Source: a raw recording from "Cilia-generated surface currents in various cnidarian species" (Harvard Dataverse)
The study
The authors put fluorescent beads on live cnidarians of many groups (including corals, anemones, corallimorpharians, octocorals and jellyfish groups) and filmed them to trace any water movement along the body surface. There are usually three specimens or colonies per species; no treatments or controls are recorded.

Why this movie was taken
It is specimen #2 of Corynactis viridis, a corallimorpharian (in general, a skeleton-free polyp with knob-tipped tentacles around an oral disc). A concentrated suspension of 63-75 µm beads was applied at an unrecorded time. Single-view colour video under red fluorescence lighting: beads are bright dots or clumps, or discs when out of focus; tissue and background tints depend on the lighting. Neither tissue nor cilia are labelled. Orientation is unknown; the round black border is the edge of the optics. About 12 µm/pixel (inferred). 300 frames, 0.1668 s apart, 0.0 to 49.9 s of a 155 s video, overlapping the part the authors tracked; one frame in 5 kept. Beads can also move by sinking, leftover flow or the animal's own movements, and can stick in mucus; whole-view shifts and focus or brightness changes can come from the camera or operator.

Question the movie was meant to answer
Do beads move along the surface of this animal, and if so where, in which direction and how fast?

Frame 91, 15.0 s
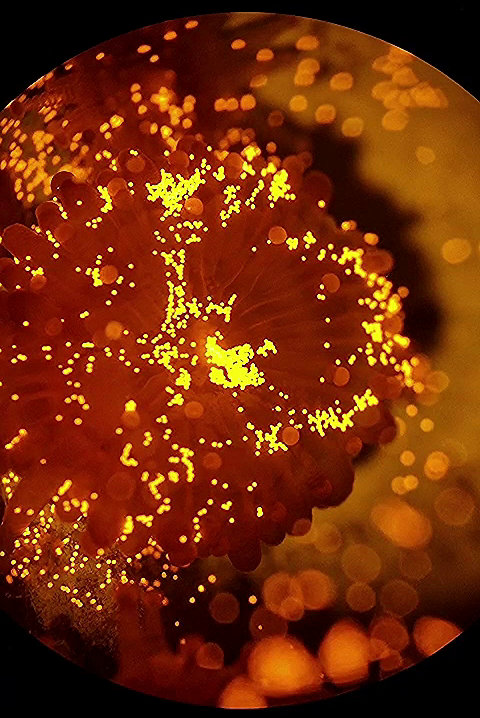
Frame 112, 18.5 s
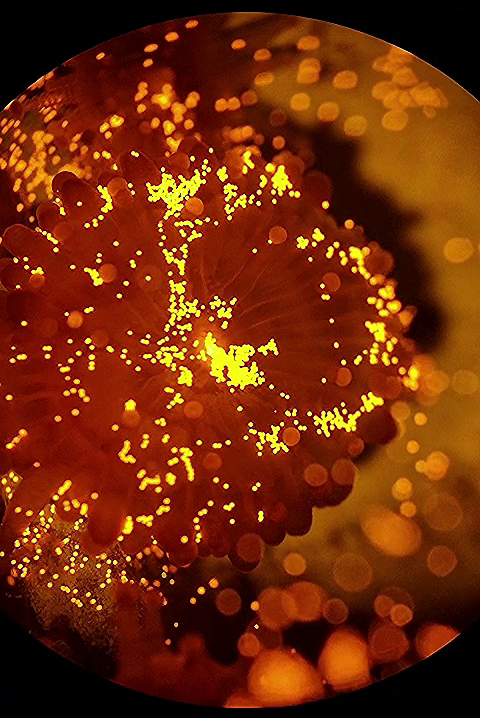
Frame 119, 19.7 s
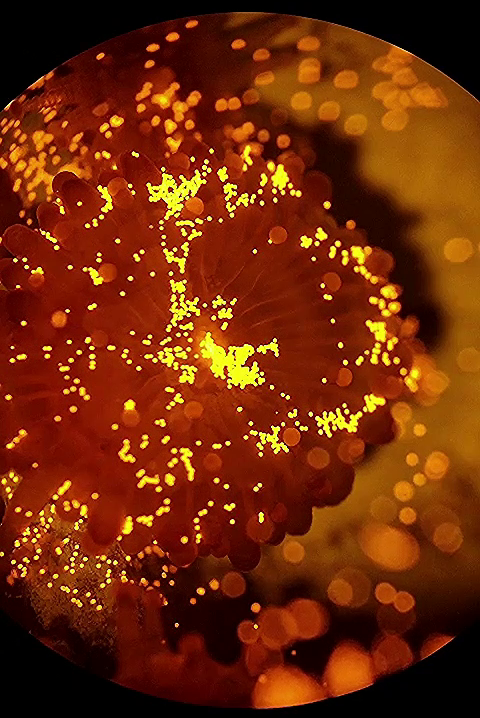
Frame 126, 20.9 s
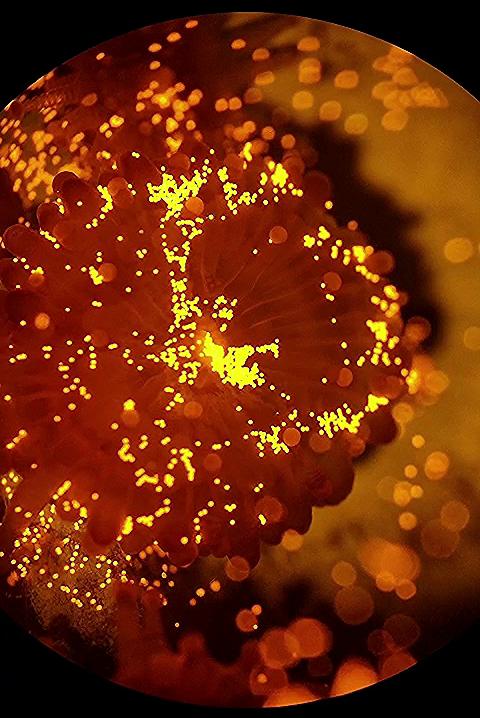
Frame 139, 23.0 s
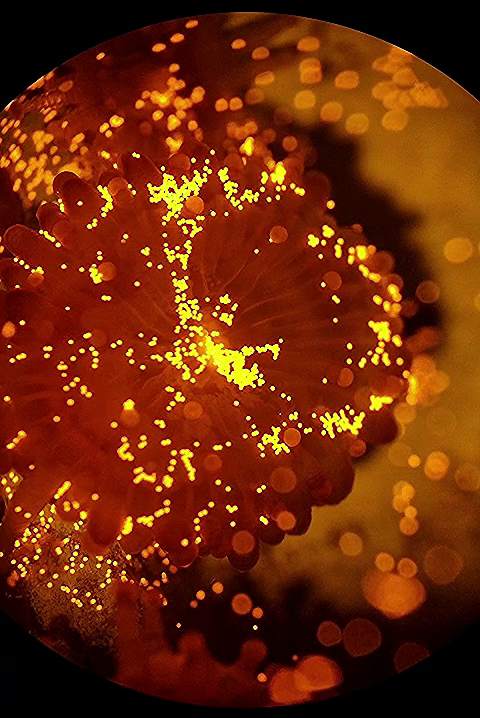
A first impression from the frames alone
One disc carries particles outward at the rim while gathering others at the mouth, then gathering takes over. Frames: until about 15 s, loose beads on the bare-sector side creep outward past nearly fixed acrospheres. From 15-18.5 s beads close to the mouth start inward while the rim still clears. After about 30 s rim motion is hardly more than tissue spreading, and inward motion dominates the centre. Established: anthozoan epidermal cilia move mucus, and reversal between rejection and feeding is reported in some anthozoans. Inference: this could be a local change of ciliary beat, two permanent ciliary zones exposed one after the other, or a mucus sheet reeled into the mouth. The beads carry no known food cue, so a switch to ingestion would be notable.

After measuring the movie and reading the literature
Beads turn from outward to mouthward on disc
On one living jewel anemone, plastic beads first crept outward over parts of the disc, and then some of those on the inner disc turned round and were carried towards the mouth, while beads at the rim only stopped.

The decisive tests of cause could not be run: neither cilia nor mucus is visible, water flow and disc slope are unknown, and the switch did not clearly repeat (0 of 2 other specimens; one weak case). What follows is about one animal.

A jewel anemone must both clean its disc and feed from it. For about 15 s beads on the bare right side move outward at 20-28 um/s, past tentacle knobs that move 0-7 um/s. Paths fan with position, but there is also a bias to the right, and the left side hardly moves. Between 15 and 25 s most beads within about 0.6 mm of the mouth come to move inward; by about 40 s so do most at 0.6-1 mm. Farther out most never turn. After 35 s the outer right side moves no faster than the tissue spreads. The first reader's description therefore holds, except that gathering takes over only the inner disc and some of it was there from the start: 58 of 160 inward onsets came before 15 s.

With tissue motion subtracted, 17 of 108 small areas changed from outward to inward and none of 108 the reverse; 72 were too slow or mixed to call, and only 8 were strong both ways. They lie mostly in two bead strips, so they are not 17 independent events. Different beads can occupy one area at different times, but 48 of 414 long tracks also turn individually. The mouth was assumed not to move. Bead area at the mouth falls as the disc beside it brightens, as swallowing would give.

Could the recording have produced this? Taking one frame in five cannot reverse such slow motion. A flat view could hide a change from dome to bowl, and medians can mix beads. The excerpt covers 50 of 155 s, so neither the start nor the later course is known.

A local change of beat and a mucus film hauled into the mouth remain equally likely. Similar late speeds out to 80 px favour a film; slower motion farther out and at frames 120-150 speaks against a stiff one. Leftover flow, rolling beads and fixed zones are less likely but alive. Specimen 3 mostly shows two zones side by side; specimen 1 shows slow gathering.

The nearest opened paper, the source (PMC13111671), reports both directions at once on large discs and mainly mouthward flow here. What may be new is only the change in time; reversal in other anthozoans is established knowledge that I could not retrieve. I score it as a new case of a known kind.

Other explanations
Beat change and mucus haulage: about 75% together, undecided (see explanation).
Two fixed ciliary zones as the whole account: about 8%. For: the outer right never turns; 12 of 108 cells are inward and 7 of 108 outward throughout; specimen 3 looks mostly like this. Against: 17 of 108 cells change sign. A fixed rim zone with a switching inner zone is compatible.
Leftover pipetting flow, then steady inflow: about 8%. For: the early motion is biased to image right and decays. Against: directions fan on the bare side (-23, -15, -1, +14, +47 degrees), and floating blurred beads lower right go left and down, by eye only and at another depth.
Beads rolling as the disc changes from dome to bowl: about 7%. Beads are denser than water; slope is not visible in one view. Not tested.
Tissue or mouth movement, camera, focus or tracking: about 2%. Knob motion is outward, opposite to the inflow, and was subtracted with a model from at most 8 knobs; the mouth itself was not tracked.
Test status: place test passed in part, onset-distance test weak, replicate test not passed; flow, slope, mucus and cilia tests could not be run.

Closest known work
Nearest opened: PMC13111671, same data and species. Same: both directions at once on large discs, C. viridis mainly mouthward. Left as new: a change of direction in time at the same places, in one specimen; not found in the parts read.
PMC13319206 (opened, passages): black corals; cilia carry particles to the mouth, ingestion seen. Differs: other order, no reversal found in the passages.
Yonge and Lewis & Price: known only through PMC13111671; originals not opened.
Ciliary reversal in feeding anemones and corals: established knowledge from memory, not found in ten searches, so a lead.
PMC11816139, PMC12998434 (abstracts only, not opened): anemones eat plastic, with or without food flavour; no transport reversal described.

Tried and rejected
Lean towards mucus haulage withdrawn: speed falls with distance at frames 120-150 and beyond 80 px later. Specimen 3 as a repeat withdrawn: 2 of 51 cells at the larger cell size. A front speed is not claimed, because the two inner distance bins cross together and onset is not monotone. Uniform translation as the early pattern: rejected, though a rightward bias remains. Knobs F and H left out of the tissue fit; C and G not used late. Glow as a clock for first swallowing: rises clearly only after about 40 s, with a transient at 18-24 s. First script failed, including the drift measurement.

